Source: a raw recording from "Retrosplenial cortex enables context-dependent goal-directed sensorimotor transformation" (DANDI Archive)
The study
Thirsty head-fixed mice can earn water by licking within 1 s of a brief single-whisker deflection, but only during one of two background noises, alternating every 20 trials; licking after a tone is always rewarded. The authors ask how context changes cortical activity between sensation and movement.

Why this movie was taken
One of many task sessions, not chosen for its content. Awake mouse PB189, left dorsal cortex, widefield through the skull; no single cells resolved. jRGECO1a (line inferred): brighter means more population calcium, but blood volume also alters brightness (no haemodynamic correction). One dF/F panel, each pixel's 25th percentile subtracted, black -4.1%, white +12.6%. Anterior right, lateral up, midline along the bottom; top right corner is outside the brain and may flicker. Approximate atlas positions (x from left, y from top, %): whisker S1 (36,42), whisker S2 (34,26), tongue/jaw S1 (61,41), tongue/jaw M1 (74,52), whisker M1/M2 (70,81), retrosplenial (43,90). 200 frames, 0.15 s apart (15 raw averaged), 0-29.85 s; pixels 27.8 µm, enlarged 2x. Pink noise (whisker rewarded): whisker deflection 2.9 s, first lick ~3.6 s, water; no-stimulus trial 12.0 s, no lick response; whisker deflection 23.1 s, no lick response. Other movements are not listed. No laser listed.

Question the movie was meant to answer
Does cortical brightness change around these events or between them, and if so where and when?

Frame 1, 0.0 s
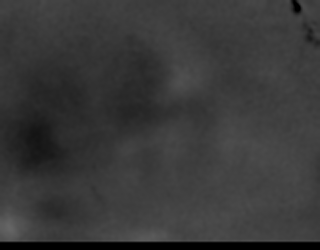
The left dorsal cortex of an awake, thirsty mouse is close to its quiet reference level, 2.9 s before a rewarded whisker deflection. Most of the sheet sits near zero dF/F, with no area strongly active. Whisker S1 and its surroundings are slightly below their neighbours, and a posterior patch, probably visual cortex, is lowest. Small patches at the posterior midline, along the retrosplenial edge and just lateral to tongue/jaw S1 are slightly raised. Such uneven patterns probably reflect ongoing activity, though blood volume could contribute, and one frame cannot separate them.

jRGECO1a brightens when calcium enters spiking neurons, so each pixel pools many cell bodies, dendrites and axons. From other work, a whisker deflection reaches S1 through brainstem and thalamus within about 10 ms, and S1 excites whisker S2 and whisker motor cortex. Licking engages tongue/jaw motor and sensory cortex, with feedback from the moving tongue and jaw. With 0.15 s frames, the fastest of these steps will merge.

Pink noise signals that whisker deflections pay, so the experiment asks how context shapes the path from touch to lick. Here, one deflection followed by licking can be compared with one that is not, and with a no-stimulus trial.

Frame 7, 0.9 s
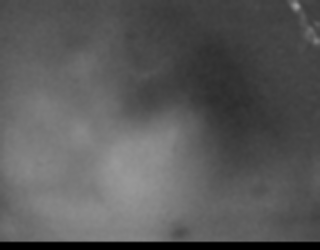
Posterior and medial cortex becomes active as a broad sheet two seconds before the whisker deflection, so neither stimulus nor reward can have caused it. A weak spot posteromedial to whisker S1 comes first, then at 0.6 s a brief patch between whisker S2 and tongue/jaw S1, probably another face region of S1. That patch fades as the medial edge brightens, and within one frame (0.8 to 0.9 s) dF/F rises to roughly 5% between whisker S1 and retrosplenial cortex, over probable trunk and limb S1 and parietal areas, and also over the formerly low visual patch.

A rise this fast suggests synchronous calcium entry, since blood volume usually changes more slowly. An unlisted body movement or a spontaneous wave could drive it; the flip at the edge outside the brain fits movement but does not establish it. Cortex anterior to tongue/jaw S1 dims meanwhile, from lower activity or blood volume, so this is not a uniform, whole-cortex arousal rise.

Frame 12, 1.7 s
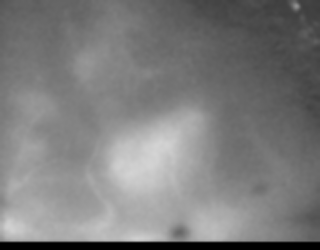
Activity that began as a broad posterior-medial sheet condenses into a compact, sustained focus, probably limb S1 (hindlimb toward forelimb), still more than a second before the whisker deflection. By 1.1 s this wedge, between whisker S1 and the medial cortex with its tip reaching toward tongue/jaw S1, has sharp edges and outshines its neighbours, while the probable visual patch rises briefly and then fades by 1.4 s. The focus persists and reaches about 9% dF/F at 1.7 s. Its shape and persistence favour limb movement with sensory feedback over a passing wave, although no movement record confirms this.

Between 1.5 and 1.7 s, a second, much broader rise lifts nearly the whole sheet, including the previously dim anterior cortex, and is strong along the midline and near medial whisker M1/M2. This could be spreading arousal or motor activity, but vessel-like lines brighten at the same moment, so blood volume or brain displacement probably contributes.

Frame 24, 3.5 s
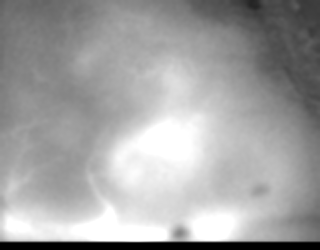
Much of the cortex brightens strongly between the whisker deflection and the first listed lick (~3.6 s), and a small touch response probably precedes the surge. A compact spot emerges at whisker S1 at 2.9 s, is sharpest at 3.0 s near 7.5%, about 2% above its level just before the deflection, and merges into the surroundings by 3.2 s. It lies beside a face S1 patch, active since 2.5 s, that fades as the spot appears. Its place and timing fit touch, although whisker S1 was already rising at 2.7 s.

Between 3.1 and 3.5 s, probable limb S1 saturates the scale (above 12.6%), as do the retrosplenial and medial motor edges. Tongue/jaw M1 and S1 rise too, and a patch posterolateral to tongue/jaw S1 climbs from about 6.5% to 10% between 3.3 and 3.5 s. This probably reflects movement preparation and early body and mouth movement with feedback; in a delayed-licking whisker task, jaw and tongue movements precede the lick (PMC8285666).

Earlier, the limb wedge lost its anterior part, leaving a round, probably hindlimb or trunk focus. The midline rise at 1.7 s roughly halved by 2.0 s and returned with vessel lines at 2.2 s, so displacement or changing blood absorption now seems likelier than spreading arousal.

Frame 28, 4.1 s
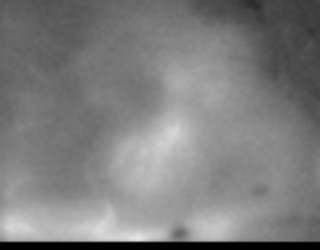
Cortical activity peaks at the first lick and then falls quickly. At 3.6 s the patch posterolateral to tongue/jaw S1 reaches about 12.5%, up from 10% in the previous frame, while probable limb S1 stays saturated. Because most of its climb came before the listed lick, mouth movement or motor preparation probably started it, with lick-related touch adding later; 0.15 s frames cannot separate command from feedback.

From 3.8 s the whole sheet dims. Probable limb S1 shrinks to a narrow oblique ridge, brightest at its probable forelimb end and near 10% dF/F at 4.1 s, so the early body movement may be ending or its input adapting. Cortex around whisker S1 falls below anterior cortex, where a faint spot beside tongue/jaw S1 persists, as continued licking could produce, though later licks are not listed.

All areas remain above reference half a second later. In Thy1 lines jRGECO1a half-decays in 0.11-0.18 s (PMC6181368), so if this mouse is similar, some firing probably continues. The midline and its vessel branch fade too; in a calcium-insensitive tdTomato mouse of this study they also brighten around licking, so blood or displacement probably contributes there.

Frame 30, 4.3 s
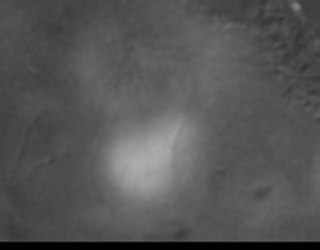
Activity is now concentrated in one compact focus, probably hindlimb or trunk S1, while the rest of the dorsal cortex falls toward reference. The focus holds near 7% dF/F as its surroundings drop to about 1-2%, so its neurons are probably still firing, perhaps driven by continuing movement or posture-related feedback. The probable forelimb tip, brightest at 4.1 s, fades to become the weaker end, leaving a round body like the one seen before the deflection. The lick-related patch beside tongue/jaw S1 is gone, although nothing here shows whether licking has stopped.

The midline and its vessel branch collapse from around 10% to roughly 2% in one frame, with fine vessel edges appearing at the same time. Blood volume and jRGECO1a decay are both probably too slow for this, so it strengthens the earlier case for displacement. The abrupt dimming across the sheet is therefore probably only partly neural; the smaller decline from 4.2 to 4.3 s fits calcium decay better.

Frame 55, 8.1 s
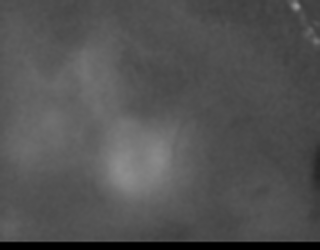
Cortex keeps reorganising without any listed stimulus: the sustained limb focus ends, visual and then face cortex pause briefly, and the focus partly restarts. By 5.0 s activity within it has shifted toward its probable forelimb end, and cortex near whisker S2 and probable face S1, posterolateral to tongue/jaw S1, rises too. This could reflect grooming, continued licking or posture changes, but no movement record separates them. By 6.3 s probable visual cortex is active near 6% while whisker S1 dips toward 1%, and the limb focus is gone by 6.9 s.

Visual cortex then falls to about -1% at 7.1-7.2 s. A second dip, near -1.5%, opens just posterolateral to tongue/jaw S1 at 7.4 s and lies over probable face S1 at 7.5 s. Both largely refill within half a second, so brief drops in firing fit better than slow blood inflow. By 8.1 s the focus is back as two lobes near 5%, perhaps neighbouring limb or trunk representations, with a weak strip near whisker S2.

Bright vessels and midline accompany the whole-sheet rise at 5.6-6.3 s. A calcium-insensitive tdTomato mouse shows similar bright vessels, so reduced blood absorption or displacement probably contributes.

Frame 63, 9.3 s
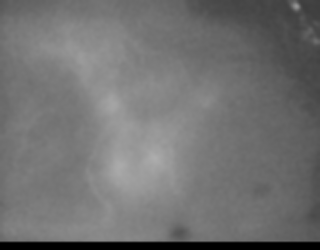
Sensory cortex moves through a sequence of body-map regions with no listed stimulus. The probable limb/trunk focus fades between 8.2 and 8.6 s as a compact spot appears at or just anterior to tongue/jaw S1. That spot weakens by 8.9 s, which suggests brief mouth or jaw movement with its feedback, perhaps a late lick or chewing. The two limb lobes then recover, reaching about 6-7% by 9.3 s.

By 9.2 s, whisker S1 lights up as a small bright spot, on a strip running from the limb lobes posterolaterally past whisker S2, while probable face S1 brightens briefly. Whisking, grooming or self-touch could recruit these face, whisker and limb regions together, but spontaneous activity could too. Whisker S1 brightness therefore does not by itself mark the experimenter's deflection.

Most of the sheet also climbs from roughly 1% to 3-4% over about a second. This could be movement-related arousal, though a darkening midline spot and emerging vessel outlines suggest blood or displacement contributes.

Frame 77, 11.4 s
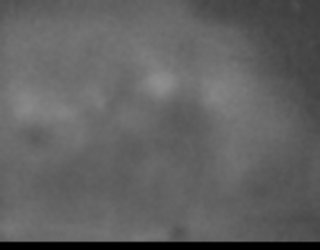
Activity leaves the body-map sequence and becomes small, brief patches, all before the 12.0 s no-stimulus trial. The limb lobes merge as they weaken, nearly disappearing by 10.1 s, while tongue/jaw S1 strengthens briefly at 9.6-9.8 s. Lateral whisker-to-face S1 then brightens at 10.4 s, followed by an anterolateral band beside tongue/jaw S1 and M1, near 5% through 11.1 s. By 11.4 s that band weakens and a compact spot, probably nose or lip S1, appears. Orofacial movement could explain this, but so could spontaneous activity.

Posterior cortex shows the opposite change, as small dips that open and close in turn. One lies near the posterior midline at 10.1 s; another, in probable visual cortex, reaches about 0.7% at 10.7 s but has nearly refilled to above 2.5% by 11.0 s. A separate dip farther posterior then nears 0.5% at 11.3 s and eases by 11.4 s as cortex just lateral to it brightens. The refilling in between favours separate local pauses in firing over one travelling pause, and each is too brief for slow blood inflow.

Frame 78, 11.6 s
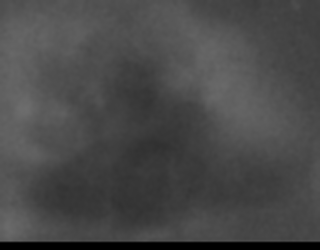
Central and medial cortex drops to its quiet reference level within one frame, still 0.4 s before the no-stimulus trial, so no listed event explains it. Cortex spanning whisker-to-face S1, probable limb S1 and retrosplenial cortex falls from roughly 2-3% to about 0%, and the probable nose or lip spot vanishes, leaving only a weak remnant anterior to it. Its brevity suggests a short burst of input, such as one small orofacial movement, although spontaneous activity remains possible.

The anterolateral band beside tongue/jaw S1 and M1 stays near 2%, as does lateral posterior cortex, so their neurons may still be firing while central circuits fall quiet. The region outside the brain barely changes, which argues against a simple lighting drop. So quick a fall is possible for calcium alone if firing nearly stops, since jRGECO1a half-decays in 0.11-0.18 s in Thy1 lines (PMC6181368), and the compact nose or lip spot, which displacement would not erase, falls just as fast. The dark midline spot disappears simultaneously, however, so blood or displacement may add to the broad change. The small posterior trough blurs without moving, as a local pause would.

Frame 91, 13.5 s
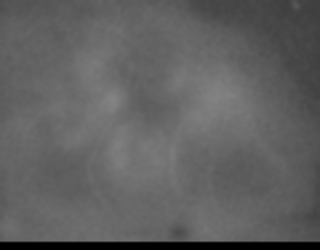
Posterior and lateral cortex probably falls nearly silent in a brief, deep pause, and limb and whisker cortex then become active again. The pause starts before the no-stimulus trial: by 11.8 s a compact trough near -3% covers probable visual cortex and reaches toward whisker S1. At 12.0 s, within one frame, it hits the scale floor (-4.1%) in visual cortex, engulfs whisker S1 and face S1 near -3% and pulls limb S1 to about -2.4%, so about a quarter of the sheet lies below -2%. By 12.2 s it has split into two troughs, in visual cortex and face S1, with a dim band between them, while medial cortex brightens. Most of this recovers by 12.6 s, too quickly for blood volume alone. Spread from visual to face cortex and two linked pauses both fit. Low arousal can bring such local silences in other mice (PMC4686423), but arousal is not recorded here.

Probable hindlimb or trunk S1 rises by 12.9 s, and a small whisker S1 spot lights at 13.2 s without any deflection, perhaps from self-generated whisking or rebound firing. By 13.5 s most of the sheet reaches about 3-4%, including cortex beside tongue/jaw S1 and M1, despite no lick response. Vessel edges turning from dark to bright suggest displacement or blood contributes to this broad rise.

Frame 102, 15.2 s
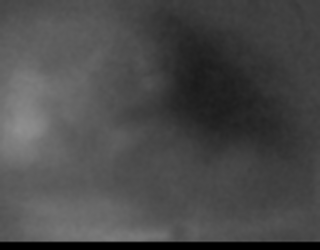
Cortex swings between local silence and activity, ending with posterior cortex active and mouth cortex suppressed. The mouse has no listed event here, more than a second after the no-stimulus trial. Most of the sheet first brightens, most strongly near tongue/jaw S1 and M1, with vessel edges suggesting displacement or blood contributes. At 14.1 s a compact trough opens in probable visual cortex, near -1% by 14.4 s and -2% at 14.7 s, joined at first by a smaller, briefer one in face S1. By 14.8 s two foci of about 5% light up: one just anterior to whisker S1, probably rostral whisker or nose S1, and one at tongue/jaw S1. Whisking and mouth movement or rebound firing could drive them.

By 15.2 s this has reversed: tongue/jaw S1, M1 and cortex lateral to them fall to about -2%, while far posterior cortex, overlapping the former trough, reaches about 5%. The stable region outside the brain argues against a lighting drop, and blood inflow is probably too slow. Alternating pauses and rebounds, as in low-arousal slow waves, fit best, but these steps do not trace one smoothly travelling pause.

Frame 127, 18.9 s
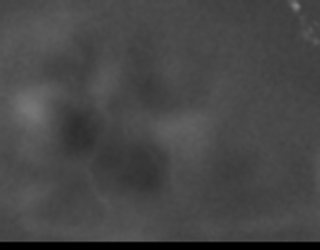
Cortex keeps alternating between local pauses and activity, with no listed event, and compact bursts in face S1 bracket the sequence. At 15.3 s face S1 flashes to about 4% as limb S1 dips; within one frame face and tongue/jaw S1 fall below -2%. By 15.8 s the anterior-lateral trough nears -3% across face S1, while probable limb S1 stands out beside it and reaches about 4% by 16.2 s, as anterior cortex recovers.

Visual cortex, active near 5% at 15.9 s, then falls to about -3% at 16.5 s and to the scale floor (-4.1%) at 16.8 s. It is still near -2% at 17.1 s, as limb and medial cortex brighten, and largely refills by 17.4-17.7 s. A shallower dip, about -1%, follows at 18.2-18.3 s, slightly more anterior. At 18.8 s face S1 flashes again, to about 5%, beside a dim limb S1; by 18.9 s the burst has vanished, leaving small dips near -1% between visual cortex and whisker S1 and in limb S1.

Bursts lasting one frame suggest synchronised firing, perhaps from brief orofacial movements or rebound after a pause. Swings of several percent within 0.3 s make slow blood inflow an unlikely main cause. Vessel edges reversing contrast still suggest blood or displacement contributes, and the flip outside the brain by 15.8 s fits a small movement.

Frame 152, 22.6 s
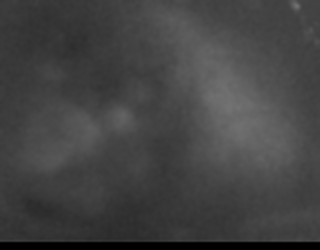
Separate cortical territories fall silent together, and anterior cortex then becomes active in repeated bursts, all before the 23.1 s deflection. Pauses near -3% cross limb S1 at 19.1 s and tongue/jaw S1 at 19.2 s. At 19.5 s two reach about -3.5%: one fills a band anterolateral to tongue/jaw S1 and M1, the other probable visual cortex with a weaker extension into whisker S1, while medial cortex stays near 1%. By 20.1 s visual cortex has rebounded and the deepest trough lies in probable face S1.

Anterior activity then pulses rather than spreading steadily. Between face and tongue/jaw S1 it reaches about 7% at 21.5 s, falls below 3% at 21.6 s, exceeds 7% over a larger area at 21.8 s, falls again, and returns at 22.1-22.2 s over tongue/jaw and probable forelimb cortex. Rhythmic mouth or forelimb movement could drive this; so could intrinsic 2-4 Hz rhythms, recorded in awake mouse barrel cortex (PMC9395246), though 0.15 s frames may misjudge the rate. By 22.6 s fading activity occupies nearly the same anterior band and visual patch that had paused, as if each territory switches as a unit. Dark vessels and midline at 20.7 s suggest blood or displacement contributes.

A small spot near 2% already lies just anteromedial to whisker S1 0.5 s before the deflection.

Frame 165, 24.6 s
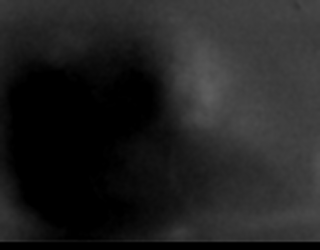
The second deflection is accompanied by a small whisker S1 focus and a modest wider rise, and then much of the cortex probably falls silent. At 22.9 s, before the deflection, whisker S1 (about 2%) and a strip toward whisker S2 are already active, while cortex around tongue/jaw S1 dips. At 23.1 s a compact whisker S1 spot sharpens to about 3%, and by 23.3 s it nears 3.6% with whisker S2 near 3%, as touch could produce. By then probable limb S1 and medial cortex dominate, suggesting body movement. Limb S1 reaches only about 5%, not saturating as before the lick, and mouth cortex stays weak, consistent with no lick response.

A face S1 focus appears for one frame at 24.0 s as posterior cortex dims. Probable visual cortex reaches the scale floor (-4.1%) by 24.3 s but partly refills at 24.5 s, while face S1 falls to about -3%. At 24.6 s both, with whisker S1, are at or near the floor, limb S1 is near -3%, and about half the sheet lies below -2%; cortex beside tongue/jaw S1 briefly stays near 2%. The refilling means this is not simple forward spread: territories that pause in turn and then coincide fit as well. It is wider than earlier pauses. Vessels outlined against dimming tissue suggest falling calcium, but blood or displacement may deepen it.

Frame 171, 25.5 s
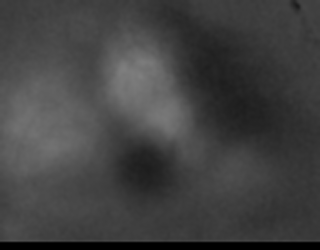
The deep pause breaks up, and the territories that fell silent rebound while neighbouring cortex stays quiet. By 24.8 s medial cortex has partly recovered, leaving two separate troughs in probable visual cortex and probable face S1, and the activity beside tongue/jaw S1 collapses. The visual trough refills from its lateral side, shrinking medially by 25.1 s, while face S1 stays locally silent slightly longer.

Face S1 then begins brightening from its anterior side at 25.2 s. By 25.5 s it forms a strip near 4%, reaching toward probable forelimb S1, and visual cortex is near 3%. Meanwhile probable hindlimb or trunk S1 and the band anterolateral to tongue/jaw S1 and M1 lie near -2%. That band had already dropped to about -2% in one frame at 24.8 s and simply recovers later, and limb S1 dips again after partial recovery, so unequal recovery times explain the pattern without an anteriorly spreading pause.

Rebound from about -4% within roughly half a second is probably too fast for blood alone, and probably reflects synchronised firing. Orofacial movement could also recruit face S1, but no lick response is listed.

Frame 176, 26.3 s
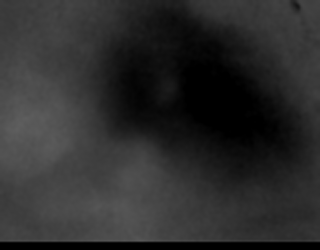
Mouth and face cortex probably falls into a second deep pause, while limb S1 emerges from its own, about 3 s after the unanswered deflection. Face S1's rebound fades from about 4% to 1% within one frame as the band anterolateral to tongue/jaw S1 and M1 nears -4%. By 25.8 s limb S1 has largely recovered, and a weak spot appears in probable forelimb S1.

The anterolateral band partly refills at 25.9 s as face S1 dims and a small dip opens in visual cortex. At 26.1 s an arc of silence joins whisker-to-face S1 with that band around a brighter limb S1. By 26.3 s tongue/jaw S1 and M1 reach the scale floor, leaving only a faint island between two troughs.

The anterior band paused first and face S1 joined later, so this cycle does not show simple anterior spread; coupled territories alternating fits better. Blood inflow alone is probably too slow for the 25.9 s reversal, but it or displacement could deepen the trough.

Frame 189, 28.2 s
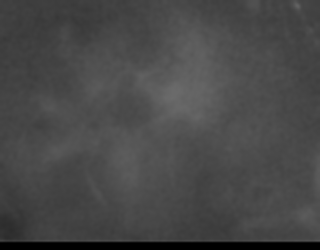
Face and mouth cortex stays mostly silent for about another 0.6 s, interrupted by one brief burst in face S1, then rebounds abruptly, and a weaker cycle of pauses follows. At 26.4 s face S1 rises from about -3% to 1% as a compact focus while the anterolateral band stays silent; one frame later it is back at the scale floor, so its circuit can still fire synchronously within the pause. By 26.6 s the trough centres on face S1, and at 26.9 s it spans face to tongue/jaw S1 at the floor, so its true depth is unknown. About two-thirds of the sheet then lies below -2%, with limb S1 left slightly brighter.

By 27.3 s that trough has refilled to near 1%, while the posterior midline is dim. So fast a recovery suggests synchronised firing rather than blood outflow alone. Visual cortex then dips to about -3% at 27.5 s as tongue/jaw S1 brightens. At 27.8-27.9 s whisker-to-face S1 dips behind a broad lateral band of activity near 3%. This posterior-then-anterior order resembles the cycle at 24.3 s, but is shallower.

By 28.2 s most areas even out near 0-2%, perhaps because territories are desynchronising. The flip outside the brain and visible vessel lines also fit a small movement.

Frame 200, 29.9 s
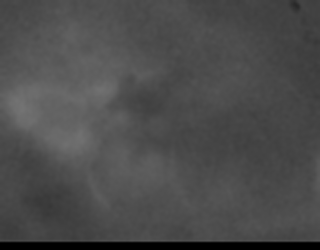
Activity sweeps through the body map, flashes once more in face S1 and then withdraws into posterior cortex, about 5 s after the last listed event. Probable hindlimb or trunk S1 brightens by 28.5 s to near 3.5% as tongue/jaw S1 fades. The main focus then moves to whisker-to-face S1 at 28.8 s, while probable visual cortex lights as a ring. By 29.1 s visual cortex has filled in and tongue/jaw S1 with its lateral neighbours reaches about 4%, while face S1 between them weakens. This order resembles a wave spreading in two directions, but movement or separately driven territories fit too.

At 29.4 s a compact face S1 focus near 5% appears for one frame, the strongest activity of this interval, perhaps from a small orofacial movement or a spontaneous burst. By 29.6 s it is gone and a small dip opens at its edge, nearing 0% by 29.7-29.9 s, much shallower than the pauses at 24-27 s. Visual cortex keeps a rim near 3%, beside dim posteromedial cortex. Persistent vessel lines leave blood or displacement possible.

Across this recording, the strongest rise surrounds the first lick, but large fluctuations arise between events, so single-trial brightness cannot isolate touch or context.

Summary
The left dorsal cortex of this thirsty mouse pools touch, movement and internally generated activity in jRGECO1a brightness. Posterior-medial cortex became active by 0.9 s and narrowed to probable limb S1 by 1.7 s, before any stimulus. After the 2.9 s whisker deflection a small whisker S1 spot peaked at 3.0 s, then limb S1 and the medial edges passed the scale maximum by 3.5 s. A patch beside tongue/jaw S1 climbed from 3.3 s, before the first lick, and peaked with it at 3.6 s, probably combining motor commands and mouth feedback. Activity then shrank to a limb focus near 7% by 4.3 s, which lapsed and returned until about 10 s.

From about 7 s, and strongly from 11.8 s, brief troughs and one-frame bursts alternated among visual, face, mouth and limb territories, probably as firing paused and rebounded. Troughs reached the scale floor at 12.0 and 16.8 s, and anterior cortex pulsed to about 7% at 21.5-22.2 s. The 23.1 s deflection came with a small whisker S1 spot and a modest rise (limb S1 about 5%). By 24.6 s floor-deep troughs covered posterior and whisker cortex; face and mouth cortex reached the floor by 26.3-26.9 s. Shallower fluctuations lasted to 29.9 s.

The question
Partly. Brightness clearly changes both around and between events. The strongest rise, in limb S1, medial cortex and mouth cortex, surrounds the first lick (3.1-3.8 s), but limb S1 was active before the deflection. A compact whisker S1 spot appears at both deflections (sharpest at 3.0 and 23.1 s), probably touch, but whisker S1 was already rising each time and similar spots occur without a deflection (13.2, 20.9 s), so neither is a cleanly isolated response. The no-stimulus trial at 12.0 s coincides with the deepest moment of a trough that began before it (11.8-12.6 s). Between events, limb activity (1.7, 8.1 s), anterior bursts and deep troughs are large. In a calcium-insensitive tdTomato mouse of this study, slow whole-sheet swings also span several percent, with bright midline and vessels around licking, but fast local changes are several times smaller; the compact foci and troughs are thus mostly neural, the whole-sheet levels less surely so. All trials shown share one context and movement is unrecorded, so context effects cannot be judged.

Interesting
1. The widest troughs come 1-4 s after the unanswered deflection (24.3-26.9 s). They could be synchronised pauses in firing, as occur locally in low arousal (PMC4686423). I am moderately confident that firing falls, but doubt that the miss caused it: troughs also reached the floor at 12.0 and 16.8 s, and another session of this mouse has an equally wide trough with no preceding miss. Haemodynamic correction, spike recordings and pupil tracking across many hits and misses would test this.

2. Probable limb S1 rises over a second before the rewarded deflection (1.1-1.7 s). Limb movement or posture feedback could drive it, and this state might favour licking. I am fairly confident that the focus is real, but unsure of its cause. Paw and body video, limb mapping, and comparing pre-stimulus activity before hits and misses would help.

3. Visual, face and anterolateral territories pause and rebound in changing order (11.8-12.6, 15.2-19.5, 24.3-27.5 s), with anterior bursts about 0.3 s apart (21.5-22.2 s). Shared thalamic or cortical inputs could switch them as units. Repeated locations make this plausible, but I have low confidence in any travelling wave, since troughs refill before their neighbours deepen (24.3-24.6 s). Faster corrected imaging with phase analysis, mouth and paw video, plus thalamic recording or silencing, could separate waves, rhythmic movement and alternation.

